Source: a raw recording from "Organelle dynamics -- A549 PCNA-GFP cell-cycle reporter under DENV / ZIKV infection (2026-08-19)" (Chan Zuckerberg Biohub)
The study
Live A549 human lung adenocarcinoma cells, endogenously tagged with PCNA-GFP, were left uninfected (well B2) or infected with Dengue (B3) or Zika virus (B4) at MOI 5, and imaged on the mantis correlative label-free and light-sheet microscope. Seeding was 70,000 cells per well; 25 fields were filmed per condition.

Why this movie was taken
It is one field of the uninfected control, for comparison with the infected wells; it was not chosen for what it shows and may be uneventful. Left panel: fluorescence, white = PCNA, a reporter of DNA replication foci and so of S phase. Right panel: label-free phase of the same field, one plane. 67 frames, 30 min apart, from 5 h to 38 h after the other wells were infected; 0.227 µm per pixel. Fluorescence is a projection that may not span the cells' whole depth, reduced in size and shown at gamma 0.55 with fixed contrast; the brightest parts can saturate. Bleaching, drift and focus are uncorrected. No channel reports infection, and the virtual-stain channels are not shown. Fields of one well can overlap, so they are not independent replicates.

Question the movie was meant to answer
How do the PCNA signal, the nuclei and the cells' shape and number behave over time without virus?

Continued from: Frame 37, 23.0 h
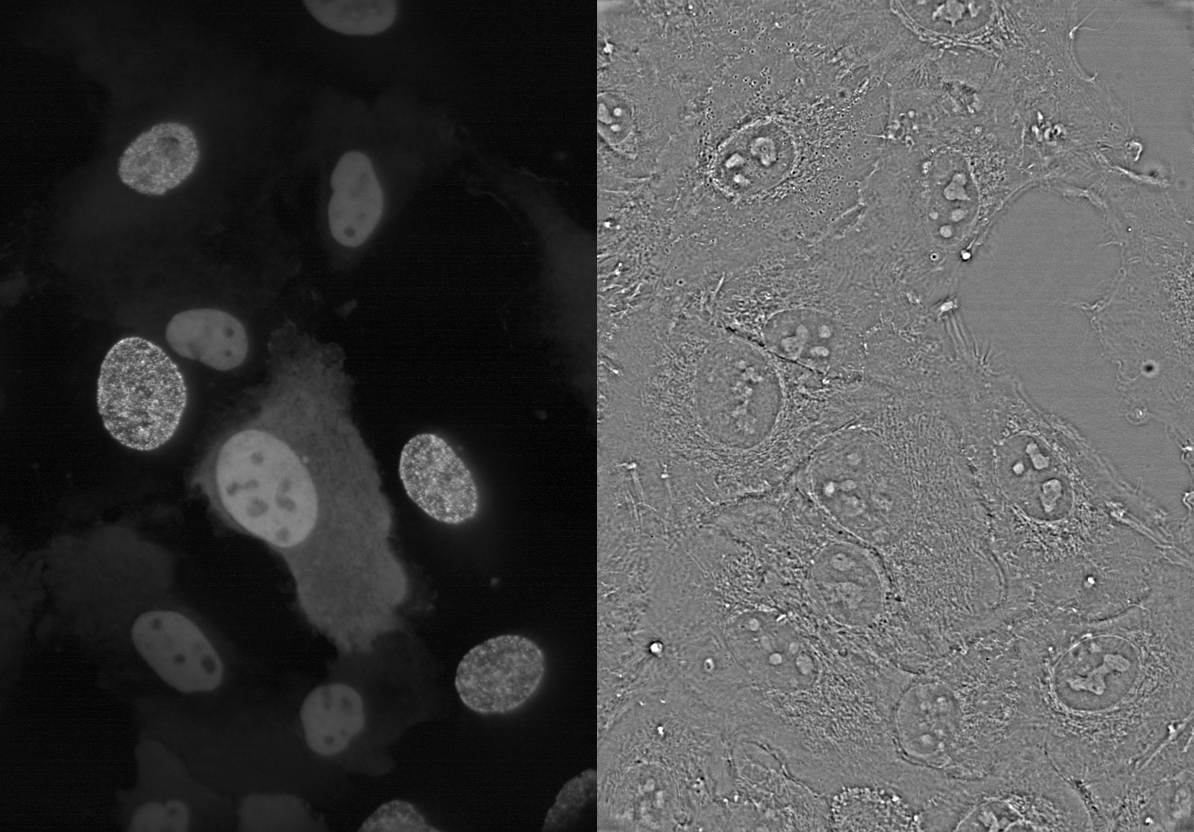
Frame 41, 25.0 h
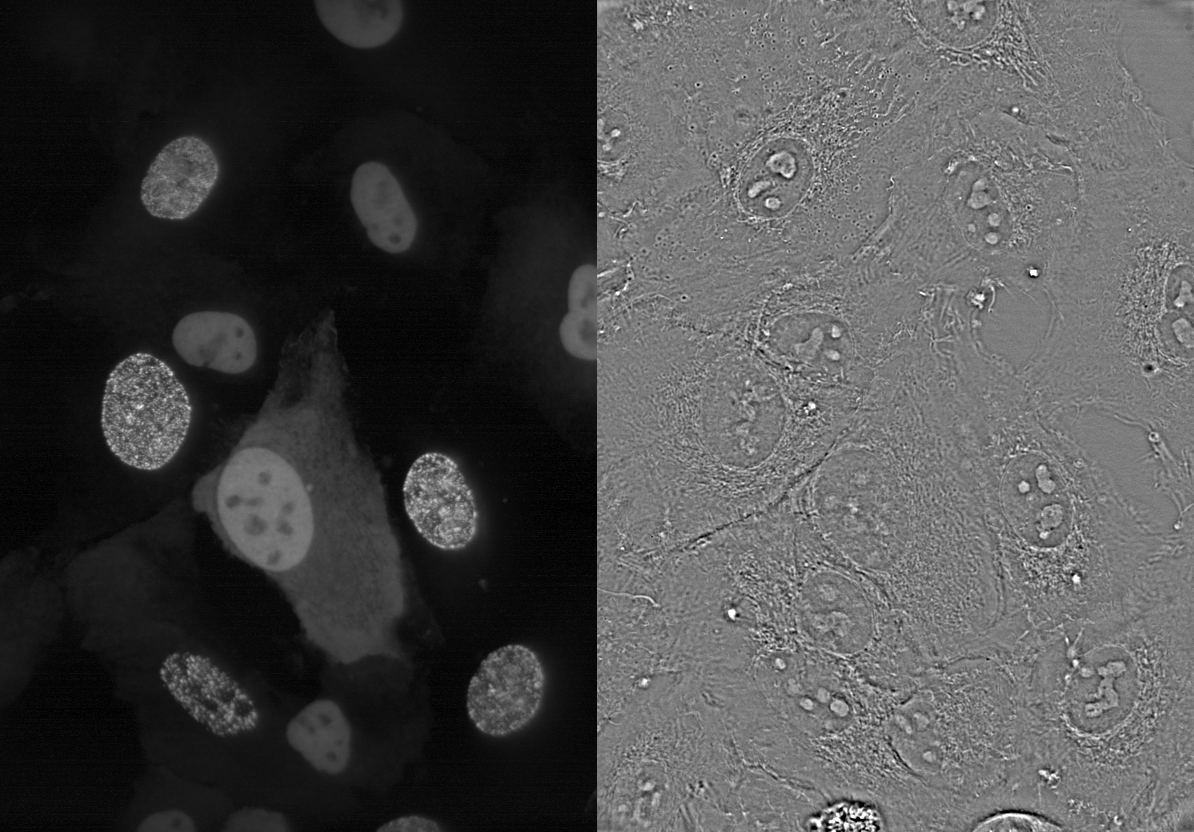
Another G1 cell commits to S phase while the longer S phases progress. The elongated lower-left nucleus, the daughter that appeared at the left edge by 17.5 h, is smooth through 23.5 h, shows a few faint PCNA specks at 24.0 to 24.5 h and is filled with foci by 25.0 h as PCNA loads onto newly fired origins. Its G1 lasted about 7 h, somewhat longer than the older sisters'. Both daughters of the 18.5 h division remain smooth, as do both 15.5 h daughters after 9.5 h. The upper-right cell, cut by the top edge, has been smooth for more than 11 h since its S phase.

The left-middle cell and the older sisters have now replicated for 12.5 to 13 h; brighter, larger foci suggest later-replicating domains. The upper-left foci stay fine.

At the lower edge, a dim cell with a granular, blebbing surface since about 20 h has shrunk and rounded by 24.0 h with PCNA throughout. Such long blebbing outlasts that of the dividing cells and favours death, though the cell is partly out of view.

The largest nucleus is still smooth after 20 h, while its cell's broad front tapers to a point. A cell with a lobed nucleus moves in from the right, and spreading margins split the remaining gap in two.

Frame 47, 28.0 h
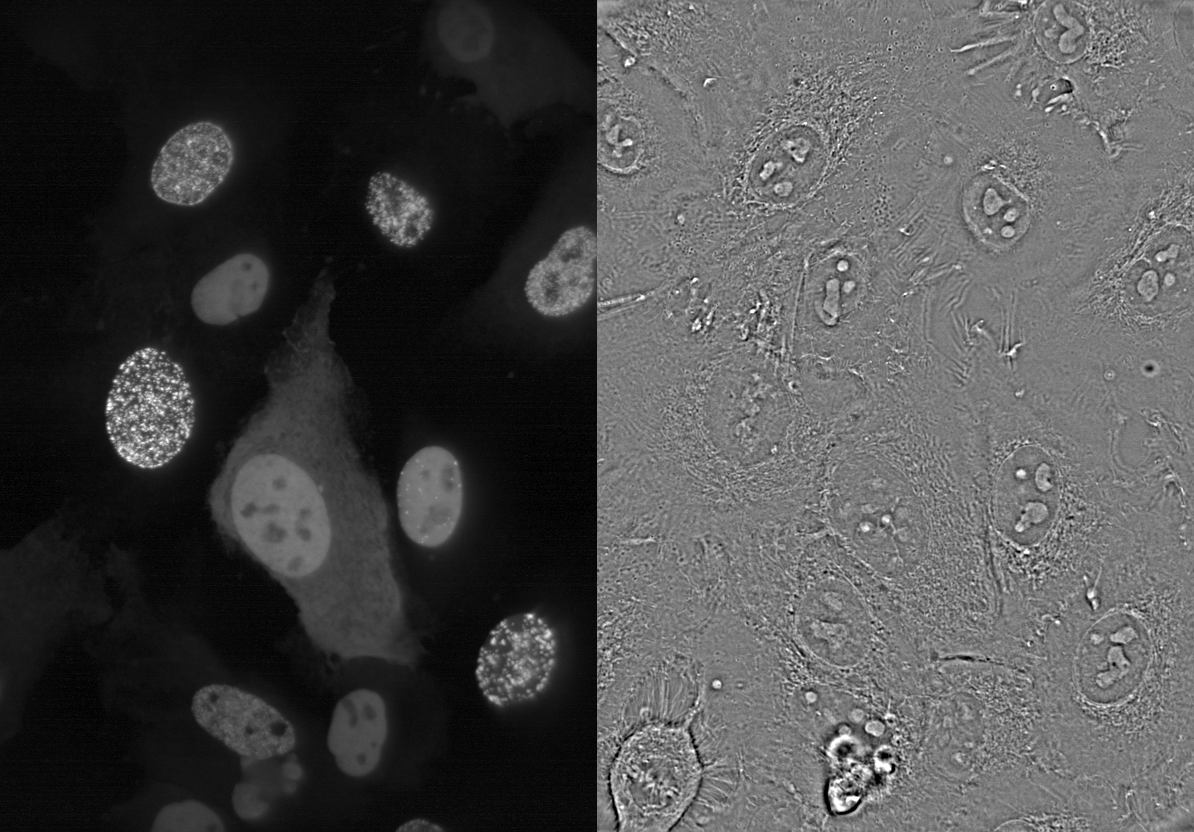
The older sister nearest the gap leaves S phase. Its PCNA foci merge into fewer, brighter clusters by 27.5 h, probably late-replicating heterochromatin, then unload within half an hour, leaving a smooth nucleus with a few scattered specks. Its S phase lasted about 15.5 to 16 h; its sister is still replicating, with coarsening foci.

Two cells enter S phase abruptly: the lobed nucleus at the right by 26.0 h, so its shape does not block replication, and one 15.5 h daughter by 27.5 h, after about 12 h. Its sister stays smooth, so they diverge more than the older pair.

At the top edge, the upper-right cell finally divides. PCNA fills it by 25.5 h, it is contracted at 26.0 h, and a blebbing, respreading daughter holds a dim reformed nucleus by 26.5 h. Its G2 lasted about 12 h, against 2 to 3 h in the earlier cells. At the lower left, a cell with almost no visible PCNA loses its nucleoli at 27.5 h and rounds onto retraction fibres at 28.0 h, as in mitosis, favouring weak or absent tagging over loss of PCNA.

The blebbing lower cell breaks into swollen fragments without forming daughters, favouring death. The largest nucleus remains smooth after 23 h.

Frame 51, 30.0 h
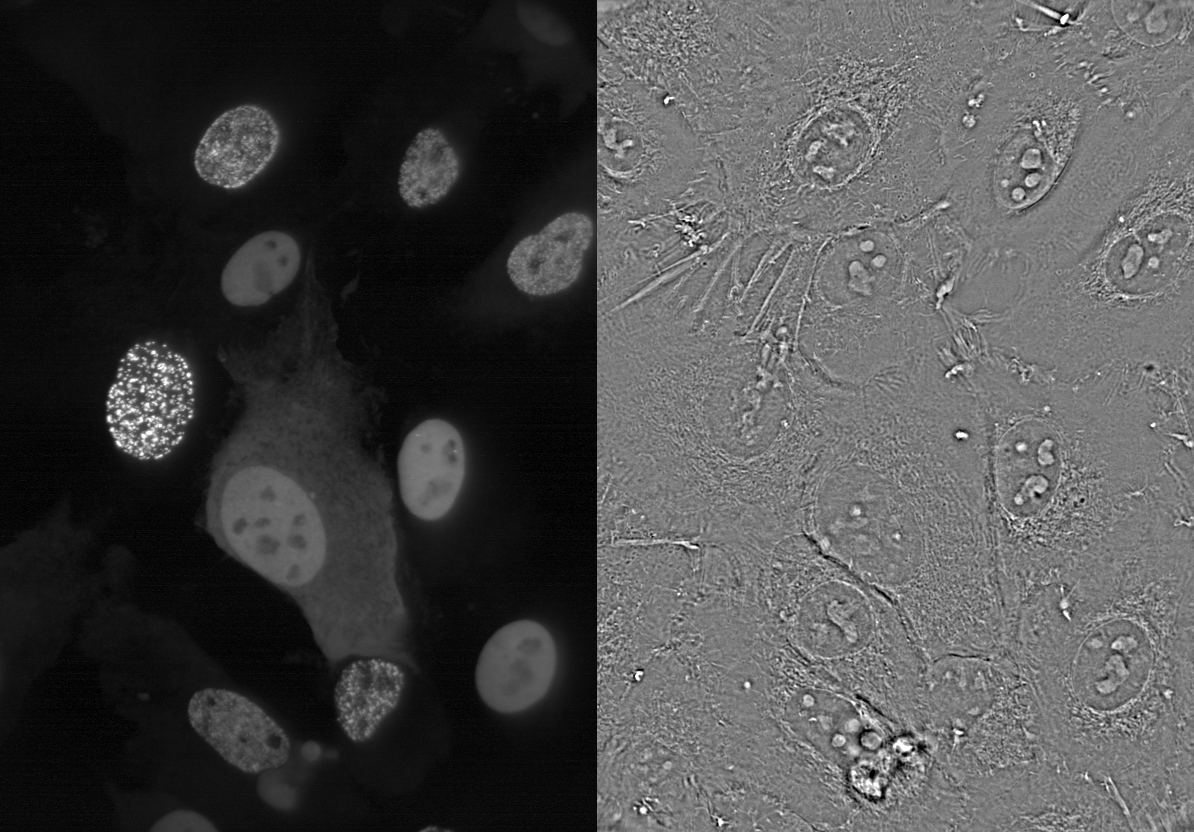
Both older sisters have now left S phase. In the one at the lower right, foci condense into fewer, brighter clusters at 28.5 h, drop to a few specks by 29.0 h and give way to diffuse PCNA by 29.5 h, as clamps unload from the last replicating domains. Its S phase lasted about 16.5 h, close to its sister's, which still holds a few faint specks. The left-middle cell has replicated even longer, nearly 18 h, and its foci have become coarser and brighter, suggesting late S.

One daughter of the 18.5 h division enters S phase abruptly, smooth at 29.5 h and full of foci at 30.0 h, after a G1 of about 11 h. Its sister, partly cut by the lower edge, remains smooth. The later-starting 15.5 h daughter's sister also stays smooth, while that daughter's own foci become finer.

The rounded lower-left cell flattens by 28.5 h, and a nucleus with several small nucleoli reappears by 29.0 to 29.5 h, so it probably divided with one daughter out of view. The largest nucleus stays smooth after 25 h, but its PCNA is about a third dimmer than at 23 h, while its cell extends a new ruffled front.

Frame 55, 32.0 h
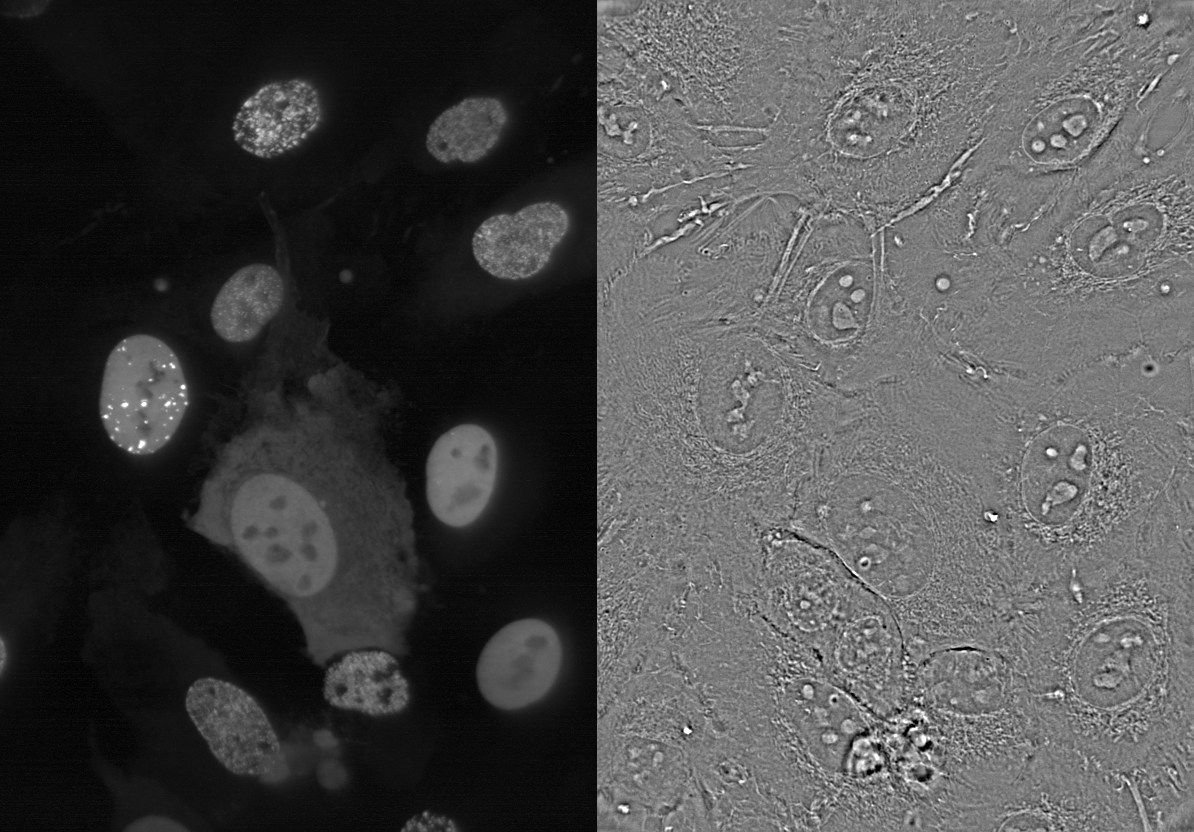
A cell without visible PCNA completes a normal mitosis beside the largest nucleus. It contracts by 30.5 h, is round on retraction fibres at 31.0 h and has split by 31.5 h. At 32.0 h, two flattening daughters show reformed nuclei in phase, still without PCNA signal. Since genome duplication requires PCNA, its protein is probably untagged rather than missing.

The left-middle cell is finishing S phase after about 20 h, the longest timed here. Its foci thin out through 31.5 h as diffuse PCNA rises, leaving a few bright clusters, mostly peripheral, at 32.0 h, probably the last heterochromatin being copied. The upper-left foci coarsen after 12 h of replication.

The remaining 15.5 h daughter finally enters S phase: it is smooth at 31.5 h and speckled at 32.0 h, after roughly 16 h against its sister's 12 h. The older sister nearest the former gap has been in G2 for about 4 h, longer than the 2 to 3 h of two earlier cells but far short of the upper-right cell's 12 h. The largest nucleus stays smooth after 27 h.

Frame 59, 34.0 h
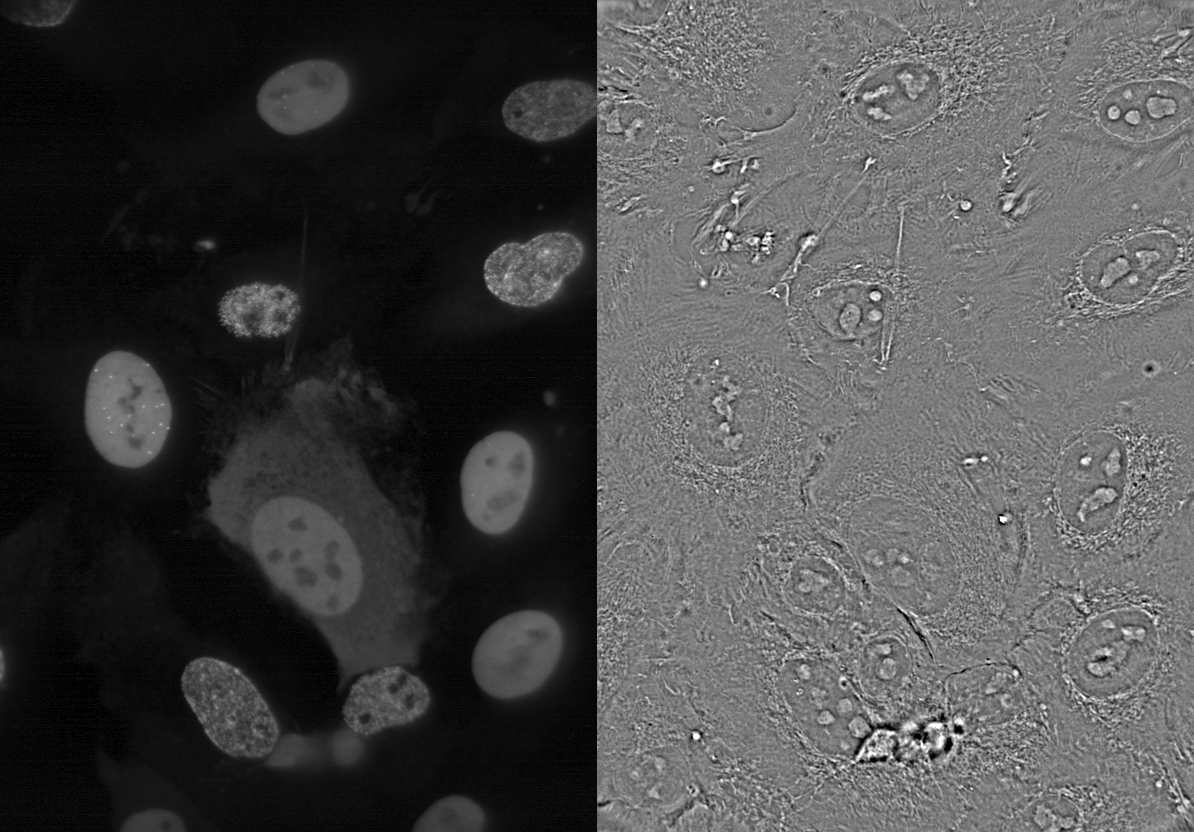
Two more nuclei leave S phase abruptly. The upper-left cell's PCNA gathers into fewer, larger clusters until 33.5 h and is almost wholly diffuse by 34.0 h, so its last replicating domains finish within one frame; its S phase lasted about 14 h. A cell at the lower edge makes the same switch by 33.5 h. The left-middle cell ends more gradually: its bright clusters are mostly gone by 32.5 h, but small scattered specks persist to 34.0 h, perhaps the last forks or post-replicative repair. The older sister nearest the former gap keeps a few fainter specks too.

The late-starting 15.5 h daughter loads PCNA strongly by 32.5 h, then its foci become finer. The lobed nucleus gains rim and brighter internal foci after 8 h, consistent with mid S. The untagged daughters consolidate nucleoli as they spread, fitting early G1.

Neither older sister has divided after roughly 4.5 and 6 h in G2, lengths that fall between the earlier extremes. The largest nucleus stays smooth after 29 h, while its cell's upper protrusion thins to a fibre.

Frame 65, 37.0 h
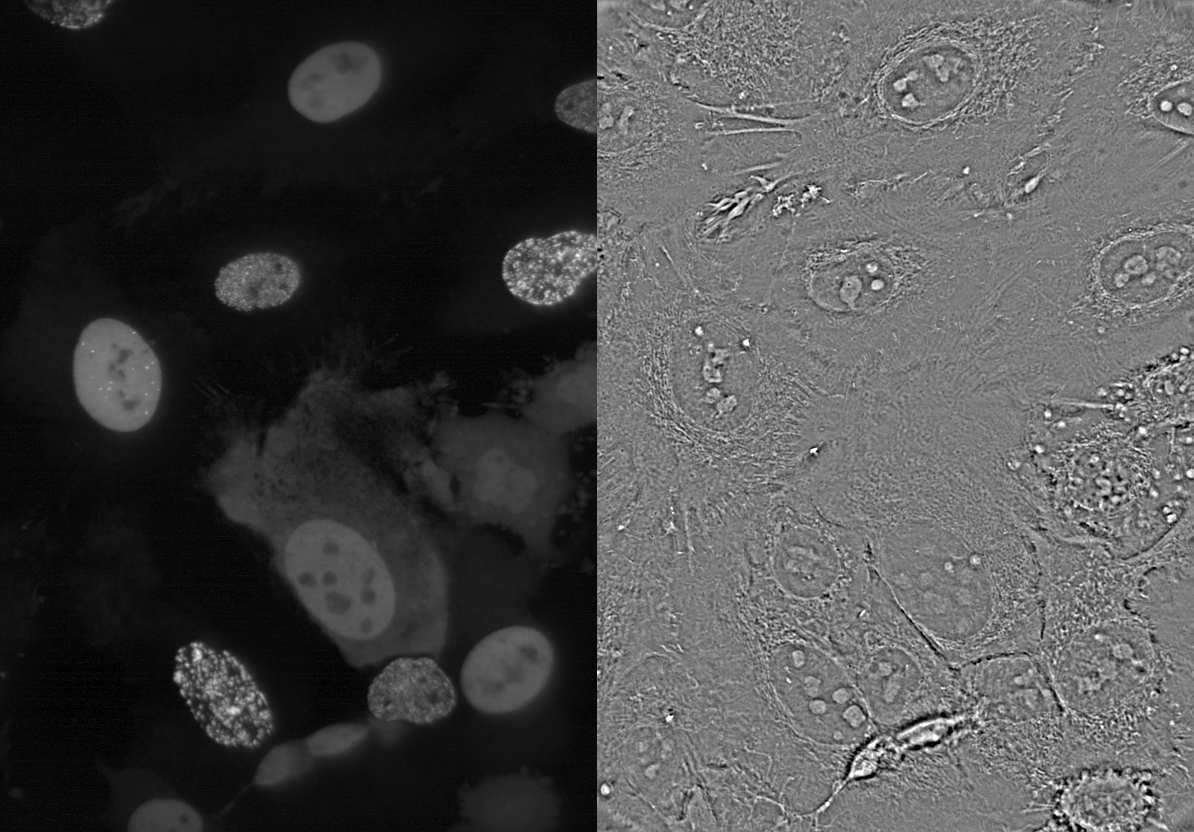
One of the older sisters, the one nearest the former gap, finally divides, showing that its long G2 was a delay and not an arrest. Its PCNA is still nuclear at 35.5 h, fills a round cell on retraction fibres at 36.0 h once the envelope has opened, and is shared between two blebbing daughters by 36.5 h. By 37.0 h they flatten, and the visible one has a dim reformed nucleus. Its G2 lasted nearly 8 h, between the 2 to 3 h of the shortest and the upper-right cell's 12 h. Its sister remains in G2 after 7.5 h.

The lower-edge cell that left S phase by 33.5 h also loses its nuclear PCNA boundary and rounds by 36.0 h, then blebs, which fits mitosis after about 2.5 h of G2, though it is partly out of view.

The elongated lower-left nucleus and the lobed nucleus now gather PCNA into bright clusters after 12.5 and 11 h of replication, suggesting late S. The left-middle cell's specks persist, making repair or stalled sites more plausible than final forks; the dividing sister carried a few fainter ones through G2, so such specks need not prevent mitosis. The largest nucleus stays smooth after 32 h, and its PCNA has faded to less than half its 23 h level.

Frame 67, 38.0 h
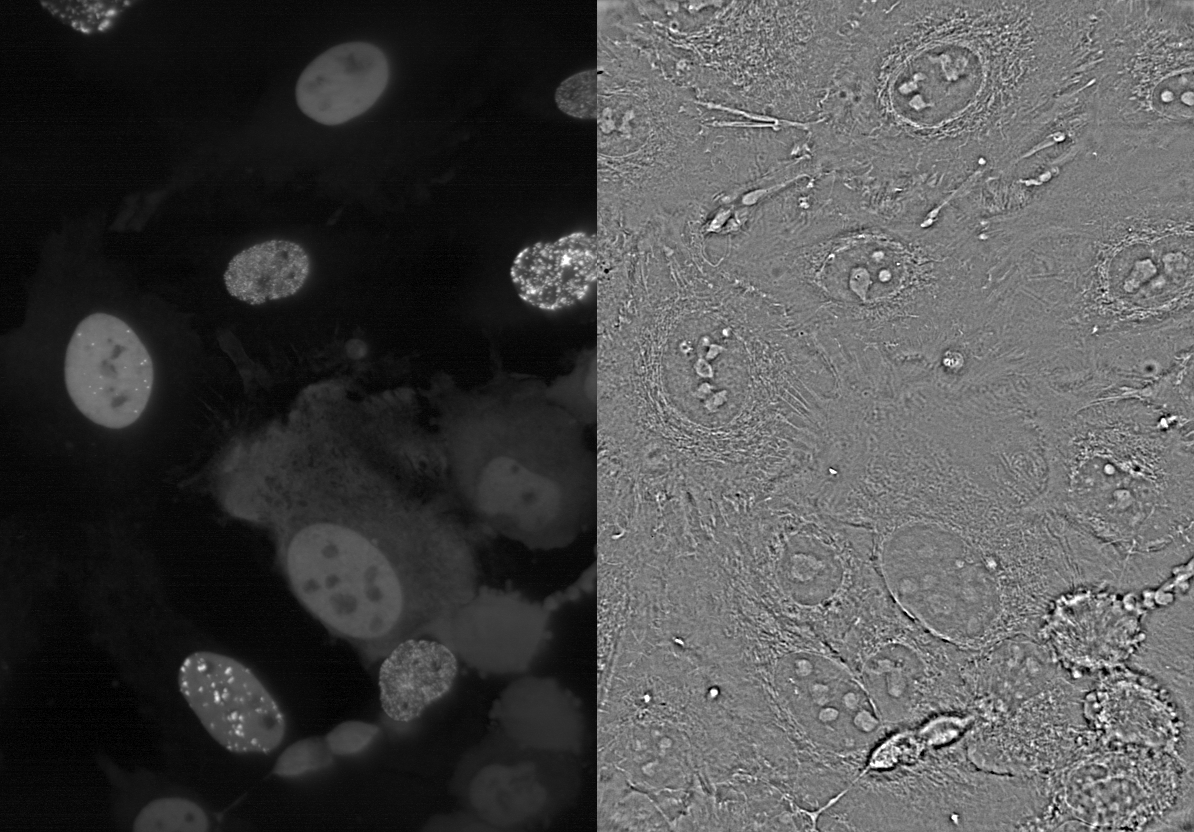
The second older sister now divides, so both siblings born at about 6 h complete a full cycle in this well. Its PCNA is still nuclear at 37.0 h. By 37.5 h the cell is round with PCNA throughout, crossed by a faint dark band that is probably the metaphase plate excluding the protein. Two blebbing daughters have separated by 38.0 h. Its G2 lasted about 8 h, matching its sister's, and their cycles took roughly 30 to 32 h. This similarity suggests inherited timing, though shared local conditions could contribute.

The first sister's visible daughter clears PCNA from its cytoplasm into a nucleus with distinct nucleoli, entering G1. A dim reformed nucleus at the lower edge supports mitosis there.

The elongated lower-left nucleus nears the end of a 13.5 h S phase: within an hour, dense clusters thin to scattered ones as released PCNA raises the diffuse signal. The lobed nucleus's clusters coarsen. The left-middle specks persist. The largest nucleus stays smooth after 33 h and has lost more than half of its PCNA signal while smooth neighbours kept theirs; tagged PCNA also declines as RPE-1 cells leave the cycle (PMC5464964). This strengthens the case for cell-cycle exit, though its cause remains unproven.

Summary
PCNA clamps polymerases onto DNA, so its shift between diffuse and focal states times replication in each A549 cell. Without virus, the cells cycled asynchronously: at 5 h four nuclei were replicating and three were smooth. S-phase entry was abrupt, with foci filling a nucleus within about an hour (left-middle cell and older sisters, 12–13 h). Foci then became finer, later coarsened into clusters, and dispersed as clamps unloaded. Four completed S phases lasted about 14–20 h. G1 lasted about 5.5–16 h, and one 18.5 h daughter was still smooth after 19 h. G2 took 2–3 h in three cells, about 8 h in the older sisters and about 12 h in the upper-right cell. Six divisions showed both daughters (around 6, 15.5, 18.5, 31.5, 36.5 and 38 h), and others were cut by the edges. Dividing cells rounded on retraction fibres, PCNA filled them once the envelope opened, and blebbing daughters then respread and re-imported it. Division, spreading and immigration largely closed the sheet by 32 h. One lower-edge cell probably died around 24–28 h after hours of blebbing, and the largest nucleus never replicated or divided in 33 h.

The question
The movie answers this partly. For individual cells the answer is clear: PCNA moves from diffuse to focal and back, disperses at mitosis and returns to daughter nuclei (5.5–6.5 h, 15–16 h, 37.5–38 h). Nuclei enlarge through G1 and S, and cells stay flat and motile except at mitosis. Cell number rises and open substrate disappears (compare 5, 16, 23 and 32 h), but cells crossing the edges prevent a true growth rate. Rounding, blebbing, cytoplasmic PCNA, a probable death, long G2 phases and a non-cycling cell all occur without virus, so none alone indicates infection. One field cannot give their baseline frequency, and some cells lack visible PCNA.

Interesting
First, the largest nucleus stayed smooth for 33 h in a motile cell with unusually strong cytoplasmic PCNA and a possible micronucleus. After about 23 h its nuclear PCNA fell by more than half while smooth neighbours held nearly steady, so bleaching alone is unlikely. Tagged PCNA also falls as RPE-1 cells become quiescent, but not in contact-inhibited HeLa cells (PMC5464964). It may be a polyploid, p53-arrested or senescent cell; I am confident it did not cycle, but unsure why. Another uninfected field of this well also holds a large nucleus with no S-phase pattern. DNA-content, p21, Ki-67 and β-galactosidase staining after imaging would test this.

Second, the left-middle cell replicated for about 20 h, then kept small PCNA specks through 38 h. These could be repair or stalled sites. An older sister kept a few fainter ones and still divided, so they need not block mitosis. EdU with γH2AX and RPA staining would separate synthesis from damage.

Third, the older sisters shared similar G1, S and G2 lengths, whereas the 15.5 h sisters entered S about 4 h apart and the 18.5 h sisters at least 8 h apart. Inherited regulators may set timing, but families are few; in RPE-1 cells most sister pairs differed in G1 length (PMC5464964). The long G2 phases could also reflect crowding or light damage. Tracking many lineages at several densities and light doses, with a CDK2 sensor, would separate these.

